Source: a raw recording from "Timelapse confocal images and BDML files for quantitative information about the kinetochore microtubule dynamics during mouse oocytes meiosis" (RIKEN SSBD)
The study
The authors film live mouse oocytes in meiosis I to study how Aurora B/C kinase and PP2A-B56 phosphatase regulate the attachment of kinetochores to microtubules.

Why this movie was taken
It is one of a series recorded to follow kinetochores and chromosomes in an experiment with the Aurora B/C inhibitor AZD1152. Green is mEGFP-CENP-C (kinetochores); red is H2B-mCherry (chromosomes). Microtubules are not labelled, so attachment cannot be seen directly. The archive labels every oocyte of the series as AZD1152-treated, but untreated controls may be included, so this oocyte's treatment is unconfirmed; dose and time of addition are unknown. Each frame is a maximum projection of 17 planes 1 µm apart, so depth is lost. The field is about 30 µm wide (0.059 µm per pixel), around the chromosomes and not the whole oocyte. There are 151 consecutive time points in 5 joined segments; the interval and real times are unknown. The file order was reversed so that the movie plays forwards (inferred). The field was apparently re-centred during imaging: sudden whole-field shifts are probably not chromosome movement, and chromosomes can leave the imaged volume. Contrast is fixed, without registration or bleaching correction; faint speckle is noise.

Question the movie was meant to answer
How do the positions and arrangement of kinetochores and chromosomes change over time in this oocyte during meiosis I?

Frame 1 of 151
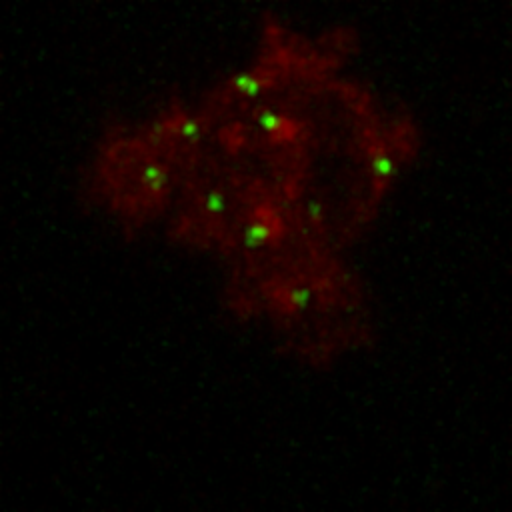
This is a mouse oocyte in or about to enter meiosis I, with 20 bivalents, each a pair of homologous chromosomes joined by crossovers and cohesin. CENP-C marks the inner kinetochore, the centromere platform on which the microtubule-binding machinery is built, and H2B marks chromatin. In meiosis I, sister kinetochores normally act together, so each bivalent should pull toward both poles from its two ends. Mouse oocytes lack centriolar centrosomes, so the spindle self-organises and many first attachments are wrong. Aurora B/C phosphorylates kinetochore proteins to release microtubules and PP2A-B56 opposes this, letting attachments stabilise. AZD1152 should tip the balance toward stabilisation, if this oocyte received it.

The chromosomes are not yet resolved as compact bivalents: H2B forms a faint, sprawling network about 20 µm across, denser in a few patches beside CENP-C foci that are probably pericentromeric heterochromatin. Only about ten CENP-C foci are visible, some double or lobed, far fewer than the roughly 40 sister-kinetochore pairs expected. Centromeres are therefore probably still clustered, though projection overlap or centromeres outside the volume could also lower the count. The foci are scattered without a plate or axis, which fits late prophase, close to nuclear envelope breakdown, but the envelope itself is unlabelled.

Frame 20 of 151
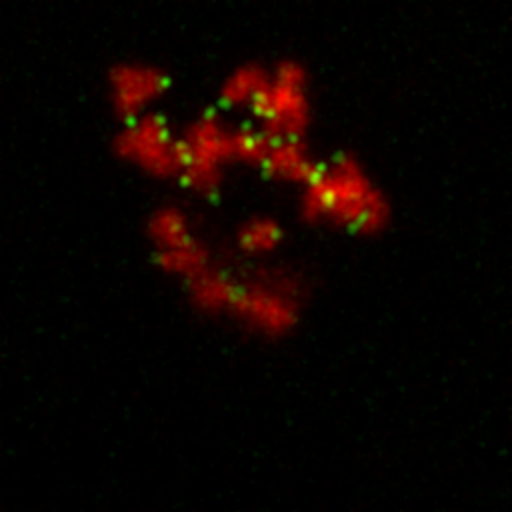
The oocyte has gone from late prophase into prometaphase I. Until frame 7 the chromatin stayed diffuse, its H2B rimming a round void that was about 9 to 10 µm wide and then shrank slightly, probably the nucleolus. Between frames 7 and 8 the rim collapsed into a solid mass about 6 µm across. H2B became much brighter locally while its total signal hardly changed, so this was compaction, not new histone. By frame 11 all the chromatin had been drawn into thick masses, as expected from condensin- and Cdk1-driven condensation; nuclear envelope breakdown and nucleolar dissolution probably fall close to this step.

The CENP-C clusters then dispersed: about ten foci became roughly 30 to 35, mostly small dots, supporting the earlier reading that centromeres were clustered. Individual centromeres are probably separating as chromosomes individualise and early microtubules pull on them.

From frame 14 the chromosome masses spread apart around a chromatin-poor centre, with many kinetochores at their edges. A growing microtubule mass could be pushing them outward, but it is unlabelled. One isolated chromosome has CENP-C foci about 2 µm apart at opposite ends, as expected for a bivalent, though this does not prove biorientation. No plate or shared axis has formed.

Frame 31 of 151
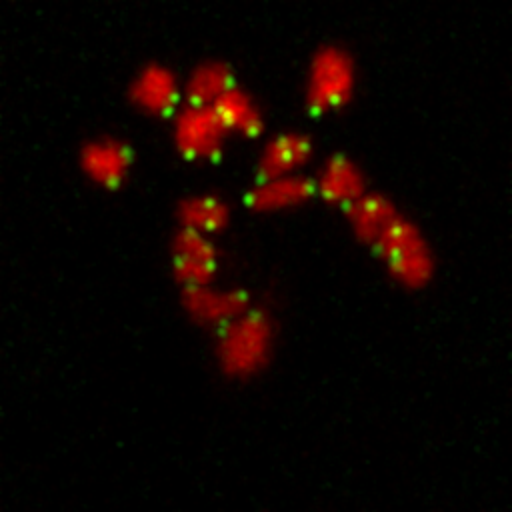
The oocyte has resolved its chromosome masses into separate, compact bivalents and arranged them around the chromatin-poor centre as an open, irregular ring. About 15 bodies can be told apart, and CENP-C foci now number about 35 to 40, close to the expected 40. Continued condensation, probably helped by forces pulling neighbours apart, would explain this. A bivalent that detached from the upper group around frames 27 to 29 now helps bridge the gap to the lower one, and the formerly isolated central bivalent has joined the lower arc.

Most outlying bivalents turn both kinetochores inward and their arms outward. In other mouse oocyte work, this layout is the prometaphase belt, in which kinetochores engage the surface of the young spindle while arms are pushed away. It suggests mostly lateral or not yet bioriented attachment. One bivalent is instead stretched, with CENP-C foci about 3.7 µm apart at its two ends, so it is probably under tension. Such ordering does not reveal whether Aurora B/C is inhibited.

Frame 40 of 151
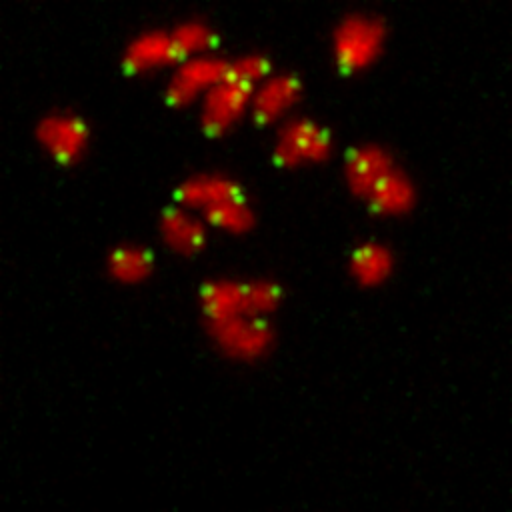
More bivalents are now being stretched end to end, which suggests their homologous kinetochores are starting to be pulled in opposite directions. In the clearest case, a bivalent at the edge of the upper group had both CENP-C foci on its inner face about 0.9 µm apart; by frame 37 they lay at opposite ends, about 3 µm apart. Rotation out of the depth axis may add to this, but the chromatin also lengthened. Several upper neighbours now span about 3 to 4 µm along roughly similar axes, so spindle forces may be becoming locally aligned.

Progress is uneven: the most outlying bivalents still turn both kinetochores inward, probably without opposing pull. The bivalent already stretched at frame 31 left its upper neighbours by frame 33 and joined the lower-left group while staying about 3.4 µm long, so tension has not fixed its position. The ring has loosened into separate bivalents and small clusters, with no plate. None of this identifies Aurora B/C inhibition.

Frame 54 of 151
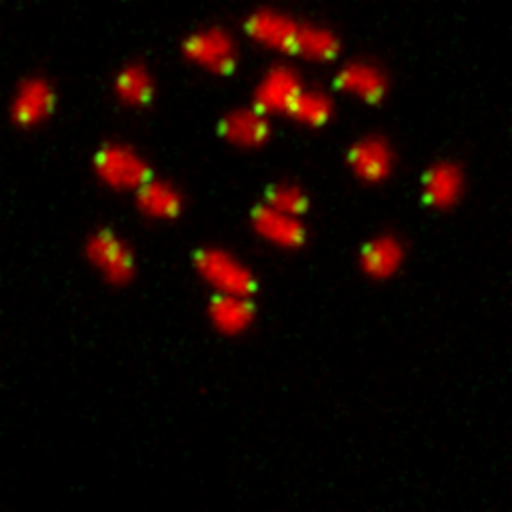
The oocyte's spindle is probably becoming bipolar: the local alignment seen at frame 40 has spread, and many bivalents now hold their two kinetochores at opposite ends along roughly parallel axes. From frames 45 to 54 their mean axis turned by about 40°, but the bivalents as a set hardly rotated: their overall layout turned by less than about 5°. Each bivalent therefore pivoted roughly in place toward the same new direction. Independent tumbling would not give one direction, and rotation of the whole oocyte in the imaging plane would have carried their positions round too, so the microtubule array probably reoriented around them.

The clusters have also separated, and all 20 bivalents can now be told apart, allowing for one overlapping pair on the flank. CENP-C foci in end-to-end bivalents lie about 2 to 3.7 µm apart, so tension is probably uneven. Several outlying bivalents still keep both foci inward, in one case only about 1.3 µm apart, and are probably not yet bioriented. Orientation is thus running ahead of congression: the bivalents remain spread over about 25 µm, with no plate.

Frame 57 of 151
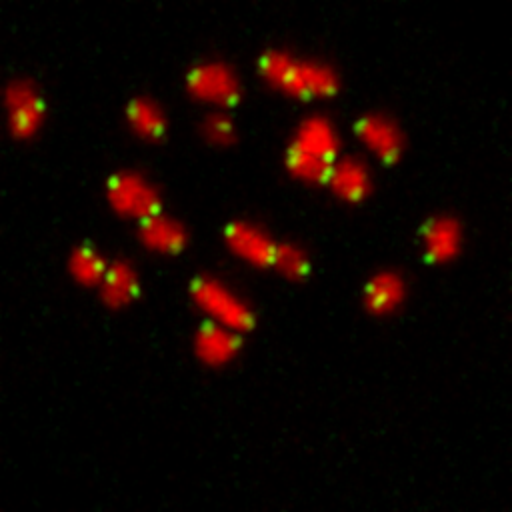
The bivalents keep their shared orientation but are still travelling along and between the spindle fibres rather than gathering at an equator. The clearest case is two central bivalents that lay side by side and now sit nearly end to end: they slid past each other by about 3 µm, mostly along their own axes, while keeping their kinetochore spacings of about 2 and 2.9 µm. Sliding without shortening suggests kinetochores remain engaged while forces toward the two poles are unequal.

An outlying bivalent also moved inward to join the upper cluster, and its CENP-C foci went from about 1.4 to 2.2 µm apart, perhaps turning toward biorientation. Another left that cluster, dimmed and now shows one focus; it is probably tilting or leaving the imaged depth, so this is not evidence of lost tension.

The overlapping flank pair has separated, confirming 20 bivalents. Two bivalents on the opposite flank still face both kinetochores inward, and no plate has formed.

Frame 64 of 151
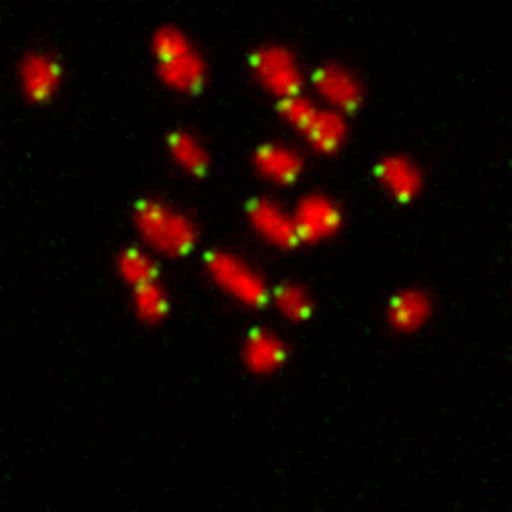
The bivalents are now moving back and forth along the shared axis without settling at an equator. One flank pair lay end to end, drew alongside by frame 59, slid out again by frame 62 (overall span about 4.7 µm), then overlapped again (about 3.5 µm). This reversal suggests that kinetochores stay engaged while the balance of poleward and antipoleward forces keeps shifting. The upper four-bivalent cluster has also broken up, two of its members moving into the centre. The longest bivalent stays stretched at about 4 µm, consistent with sustained tension.

Biorientation is probably still spreading. One outlying bivalent moved inward, turned closer to the shared axis, and its CENP-C foci went from about 1.8 to 2.2 µm apart. The dim bivalent regained two foci about 2 µm apart at frame 58, supporting tilt or depth rather than lost tension. However, two bivalents at opposite extremes still face both kinetochores inward, one pair only about 0.9 µm apart, and no plate has formed.

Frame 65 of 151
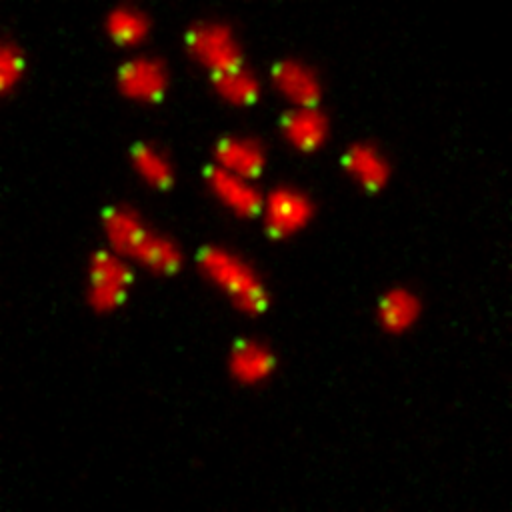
The oocyte keeps shuffling its bivalents along the shared axis, often past one another, while most kinetochore pairs stay oriented. After allowing for the shared field shift, a short bivalent slid about 2 µm to overlap the longest one; the two kept CENP-C spacings of about 2 and 4 µm. The flank pair has extended again, from about 3.6 to 4.9 µm, repeating its earlier reversals. Below it, two end-to-end bivalents drew alongside each other. Such movement with little change in stretch suggests kinetochores are still engaged, with shifting net force on each bivalent.

The upper chain also split: two bivalents travelled together along the axis while the third lagged, its foci going from about 1 to 1.9 µm apart, through turning, stretching or both.

One central bivalent instead turned its CENP-C axis by about 40°, away from its neighbours' alignment, so it is probably tilted in depth or not stably bioriented. The lower outlier still faces both kinetochores inward, and no plate has formed.

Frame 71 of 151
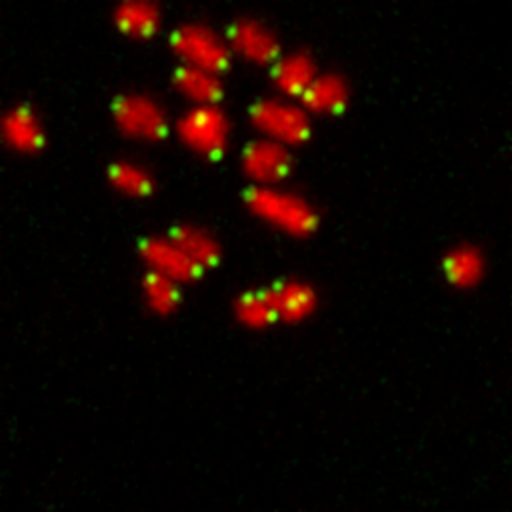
The bivalents are still shuttling over long distances along the spindle axis without collecting at an equator, although their alignment has tightened. Most kinetochore axes turned together by about 10 to 20°, and many now lie nearly parallel, supporting coupling to one microtubule array (or rotation of the oocyte).

The brightest central bivalent passed two neighbours, ending about 7 µm from its earlier position relative to them, mostly along this axis. Its CENP-C axis also swung partly back toward theirs, weakening the idea of lasting misorientation. A lower-flank bivalent left its partner, and the short one left the longest; both met the lower outlier, where the crowded foci can no longer be paired confidently. The flank pair again slid from end to end to side by side. Probably changing force imbalances or whole-bivalent transport drive this, not loss of all attachments.

The most distant bivalent remains apart, both foci facing inward and only about 0.7 µm apart, so probably not bioriented. No plate has formed.

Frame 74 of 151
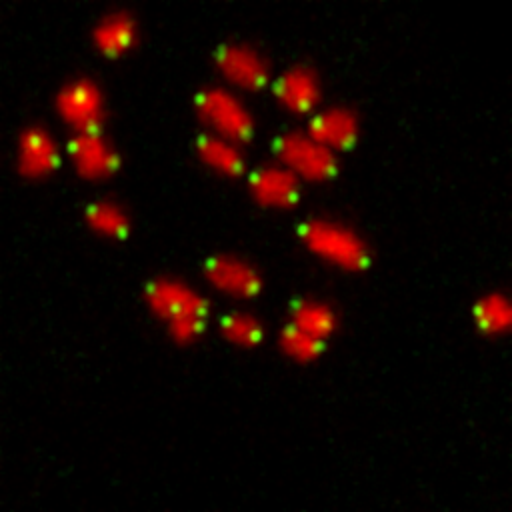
The bivalents still keep a shared axis but do not hold an equatorial position; their distribution has even loosened, with a gap several micrometres wide opening between one flank group and the central group. After allowing for the field shift, the brightest bivalent kept running the same way along the shared axis, about 8 µm further out, and joined that flank, while its CENP-C spacing stayed near 2 µm and its own axis stayed about 40° off. Such a tilted, persistently one-way traveller is probably pulled toward one pole or carried by motors along fibres, not stably bioriented. The longest bivalent remains stretched at about 4 µm.

The crowded lower group has resolved into three bivalents, each with CENP-C foci about 2 µm apart near the common axis, one focus being faint. The former lower outlier has therefore probably turned toward biorientation, though its identity within the group is uncertain.

The upper outlier instead swung its foci across the axis, about 1.1 µm apart, so it is probably still unstable. The most distant bivalent still faces both kinetochores inward.

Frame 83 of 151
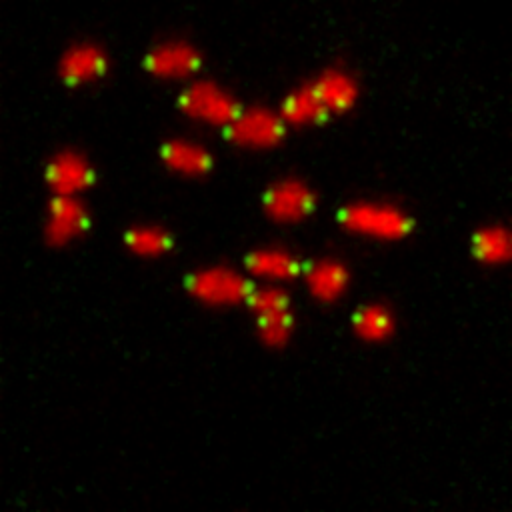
The spindle axis has turned again while bivalents still shuttle along it and fail to congress. Most kinetochore axes rotated together by about 20 to 35°, as expected for bivalents held by one array or for rotation of the whole oocyte.

Central bivalents kept sliding: one drew over its neighbour by frame 79 and had backed off by frame 80, and another separated from its end-to-end partner by frame 81. The longest stays near 4 µm, so tension probably persists while net force varies.

The brightest bivalent instead continued several micrometres outward past the flank group, both foci turning inward, and has now left the field, leaving 19 visible. The most distant bivalent, on the opposite side, came about 3 µm closer, yet its inward-facing foci remain about 0.7 µm apart. Both probably lack opposing pull, perhaps engaging only one pole.

The upper outlier's foci spread from about 1.1 to 1.9 µm after frame 81, perhaps turning toward biorientation. No plate has formed.

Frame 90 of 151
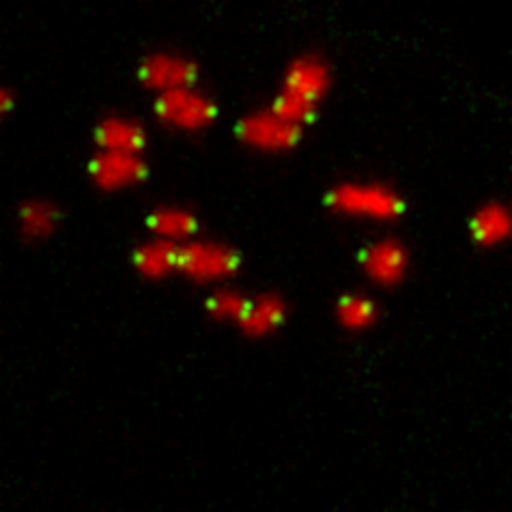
The spindle brings some bivalents into register but cannot keep them there. Around frame 87, three upper bivalents and four lower ones lay side by side with parallel kinetochore axes, like two short plate fragments about 4 to 5 µm apart along the shared axis. By frame 88 the lower file was staggered and its members were sliding apart, so neither fragment became a plate. Equatorial balancing of forces therefore probably remains weak or transient.

One member of the lower file was only passing through. It came from the centre about 3 µm to join the file at frame 86, then ran about 3 µm further toward the flank after frame 88, measured against the longest bivalent, which itself stays near 4 µm. Its departure helped leave the middle empty of chromatin. A flank bivalent moved inward about 3.5 µm, its CENP-C foci going from about 2.3 to 2.8 µm apart, suggesting opposing pull. Its former partner stayed outside and dimmed, probably leaving the imaged depth.

The upper outlier instead swung steeply off the axis and travelled outward to the field edge, weakening the earlier suggestion of biorientation. The most distant bivalent still keeps both foci inward, about 0.7 µm apart.

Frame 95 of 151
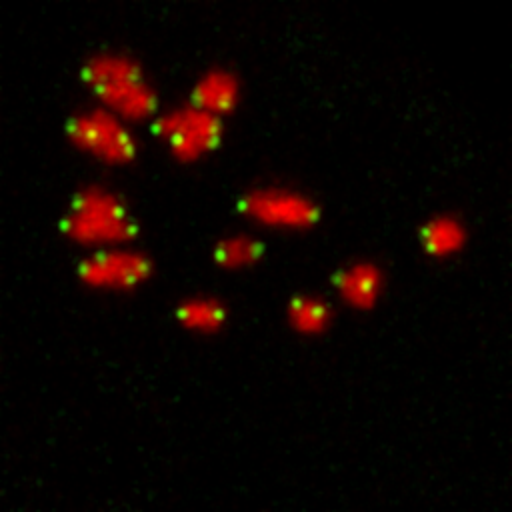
The spindle is now drawing part of the bivalent population into register, probably because poleward and antipoleward forces are becoming better balanced there. On one flank, eight bivalents in three groups spread over roughly 5 to 6 µm along the shared axis at frame 90; the outer pair slid inward, and by frames 94 to 95 they occupied about 3 µm, most with opposed kinetochores on roughly parallel axes. This is the largest plate-like file so far, but with the poles unlabelled it may not be the equator, and earlier fragments dispersed.

The remaining bivalents are still scattered. The longest drew about 1.5 µm closer to the file while staying near 4.2 µm. Two upper bivalents slid end to end by frame 93, then overlapped. A lower pair separated with CENP-C spacings of about 2 µm, so attachments probably persist. The most distant bivalent still faces both foci inward, less than 1 µm apart. Two outliers beyond the file left the field, so 17 remain visible.

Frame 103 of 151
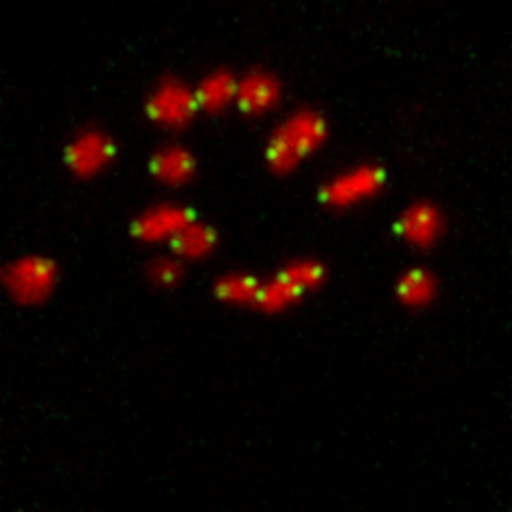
The spindle has again failed to hold bivalents in register: the eight-bivalent file seen at frames 94 to 95 broke up. By frame 98 two of its pairs had slid end to end, and the uppermost pair followed by frame 102, joining another bivalent in a chain. The file was therefore probably a transient balance of forces, not the start of a plate. The two lowest file members and a lower bivalent meanwhile closed about 5 µm on each other, both sides moving; these three then drew apart and chained end to end.

Most kinetochore axes turned together by about 20 to 30°, and the whole layout of bivalents turned with them by roughly 15°, so coupling to one array (or rotation of the oocyte) persists despite the shuffling. The longest bivalent's CENP-C spacing fell from about 4.2 to 3.5 µm, through partial relaxation or depth tilt.

Two outliers still turn their kinetochores inward, about 1.2 and 1.6 µm apart. The most distant bivalent and a dim central one faded from view, probably leaving the imaged depth, while two others came into view, leaving 17 visible around a chromatin-poor centre.

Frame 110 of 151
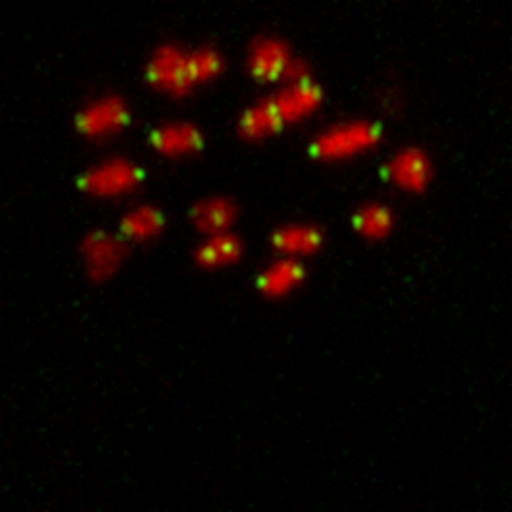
The spindle has pulled the outermost bivalents inward, but it still does not gather the set at an equator. The outlier on one flank moved about 5 µm toward the others by frame 107, both CENP-C foci still facing inward, then dimmed as it probably left the imaged depth. One opposite outlier came about 2 µm closer; its foci turned toward the shared axis and spread from about 1.2 to 1.6 µm, perhaps approaching biorientation. Its neighbour still has one focus toward the centre.

Inside this narrower spread, shuffling continues. A long, well-stretched bivalent slid outward about 3 µm after frame 107 with its spacing unchanged at about 3.4 µm, so tension probably persists while net force shifts. The lower chain separated sideways, and one member's foci narrowed from about 1.7 to 1.1 µm, through depth tilt or lost tension.

The axes barely rotated, the longest bivalent remains near 3.8 µm, and another bivalent came into view at frame 108, giving 18 around the still-empty centre. No plate has formed.

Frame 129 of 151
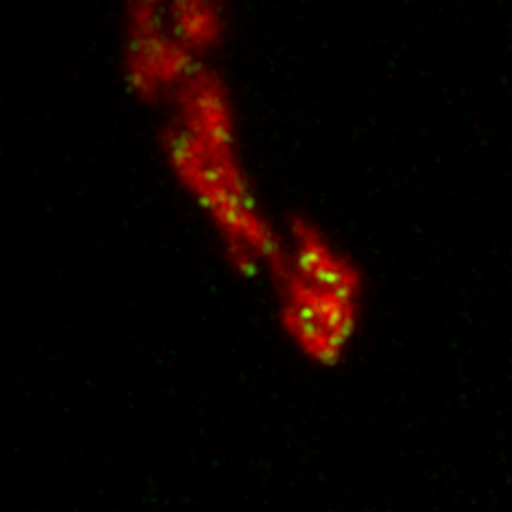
The oocyte has probably entered anaphase I without ever forming a stable plate. Until frame 116 the bivalents were compact, with kinetochores of aligned pairs about 2.5 µm apart. They were then drawn out along a common axis, to about 3.3 µm by frame 119 and 3.8 µm by frame 121, and by frame 123 chromatin trailed between widely spaced CENP-C foci that could no longer be paired. APC/C has presumably activated separase to cut arm cohesin, so homologues yield to poleward pull.

Segregation looks disordered. Five outliers were still uncongressed at frame 119, three on one side and two on the other, the latter with close foci facing inward. One of the three kept its foci about 3 to 3.8 µm apart, facing inward, on a single chromatin mass until frame 123. By frame 126 the chromatin formed long, parallel strands whose axis had swung by roughly 70°, mostly between frames 123 and 124, probably as the spindle or oocyte turned. Now one group of kinetochores has gathered at one end, but a chromatin trail studded with foci runs back more than 15 µm and leaves the field. Lagging chromosomes or unresolved bridges are likely, though projection may merge separate ones. Anaphase with unaligned bivalents fits a weakened checkpoint, as reported when Aurora B and C are both inhibited [PMC3937256], but does not prove it.

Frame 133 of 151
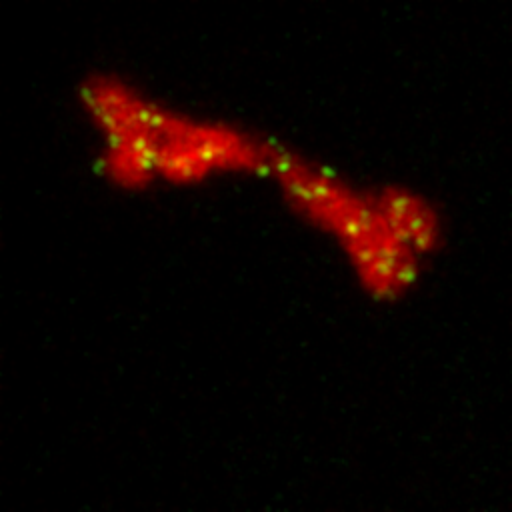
The oocyte is continuing a disordered anaphase I, and the second half of the separating set is now in view. Two broad chromatin masses lie at opposite ends of an assembly about 21 to 22 µm long, still joined by a chromatin strand. The earlier trail was therefore both the lagging material and part of the opposite group.

The strand itself is being sorted. Its leading kinetochores, several micrometres behind the nearer end group at frame 129, approached that group by frame 132, and the chromatin gap between them filled in. Other CENP-C foci at the strand's far end, about 3 to 4 µm away, did not follow; they now lie beside a thin neck that became obvious by frame 131. These opposed foci are probably on stretched, unresolved homologues, or on overlapping laggards pulled toward opposite poles.

The axis also swung by about 40° and bent at the neck, so the assembly is not simply a rigid body carried by oocyte rotation. Separation of the two sets remains incomplete.

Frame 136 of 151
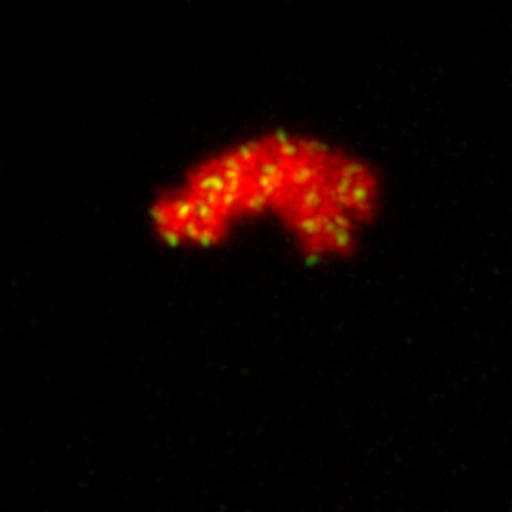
The oocyte's segregation has gone into reverse: the two chromatin masses are being drawn back together instead of completing their separation. The neck between them filled in within one frame, by frame 134, while the assembly had shortened by only about a tenth. It then shortened at every step, from about 22 µm at frame 133 to about 13 µm now, and bent into one continuous arc. Its former neck region is now a body more than 4 µm thick, and CENP-C foci are spread along the whole arc without a separating gap.

The spindle has probably lost the force or length that held the sets apart, letting unresolved chromatin links recoil or a shrinking microtubule array draw them in. Tilt into depth may add to the later shortening, but cannot readily explain a neck that filled before the assembly had shortened much. Without a membrane label, failed cytokinesis is only a guess. It would fit, though: mouse oocytes lacking both Aurora B and C activity begin to extrude a polar body and then retract it [PMC3937256].

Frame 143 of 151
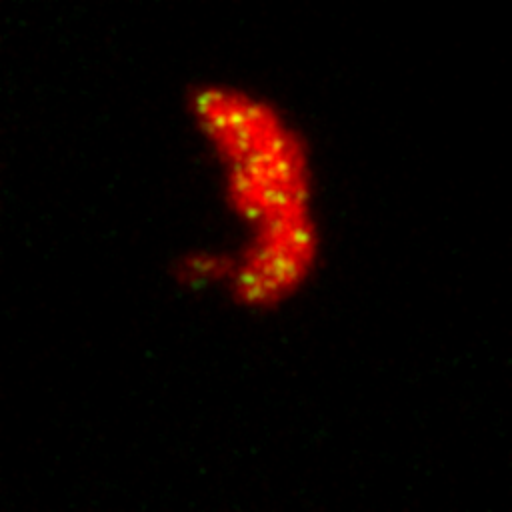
The oocyte's reversed segregation has stopped short of full collapse: chromatin remains one continuous, condensed arc with CENP-C foci along its length, not two separated sets. The arc shortened to about 11 µm by frames 137 to 138, then reached about 13 µm again as it narrowed to about 4 µm and its axis swung by roughly 70 to 80°. A remaining microtubule array may be stretching it, but a curved sheet turning edge-on would look similar. Depth tilt may therefore have contributed to the earlier shortening; dimming at frames 138 to 139 is probably depth-related too.

At one end, a few chromosomes are leaving the mass. CENP-C foci stuck out from the edge by frames 139 to 140, a chromatin lobe protruded there by frame 141, and it now extends about 3 to 4 µm outward, nearly detached. Its foci were at the front at first but now lie about midway along it, with chromatin both ahead of and behind them. Kinetochores may therefore have started the exit, perhaps on microtubules the rest of the mass does not share, but they are no longer clearly leading it. Its dimness suggests it lies partly outside the imaged depth.

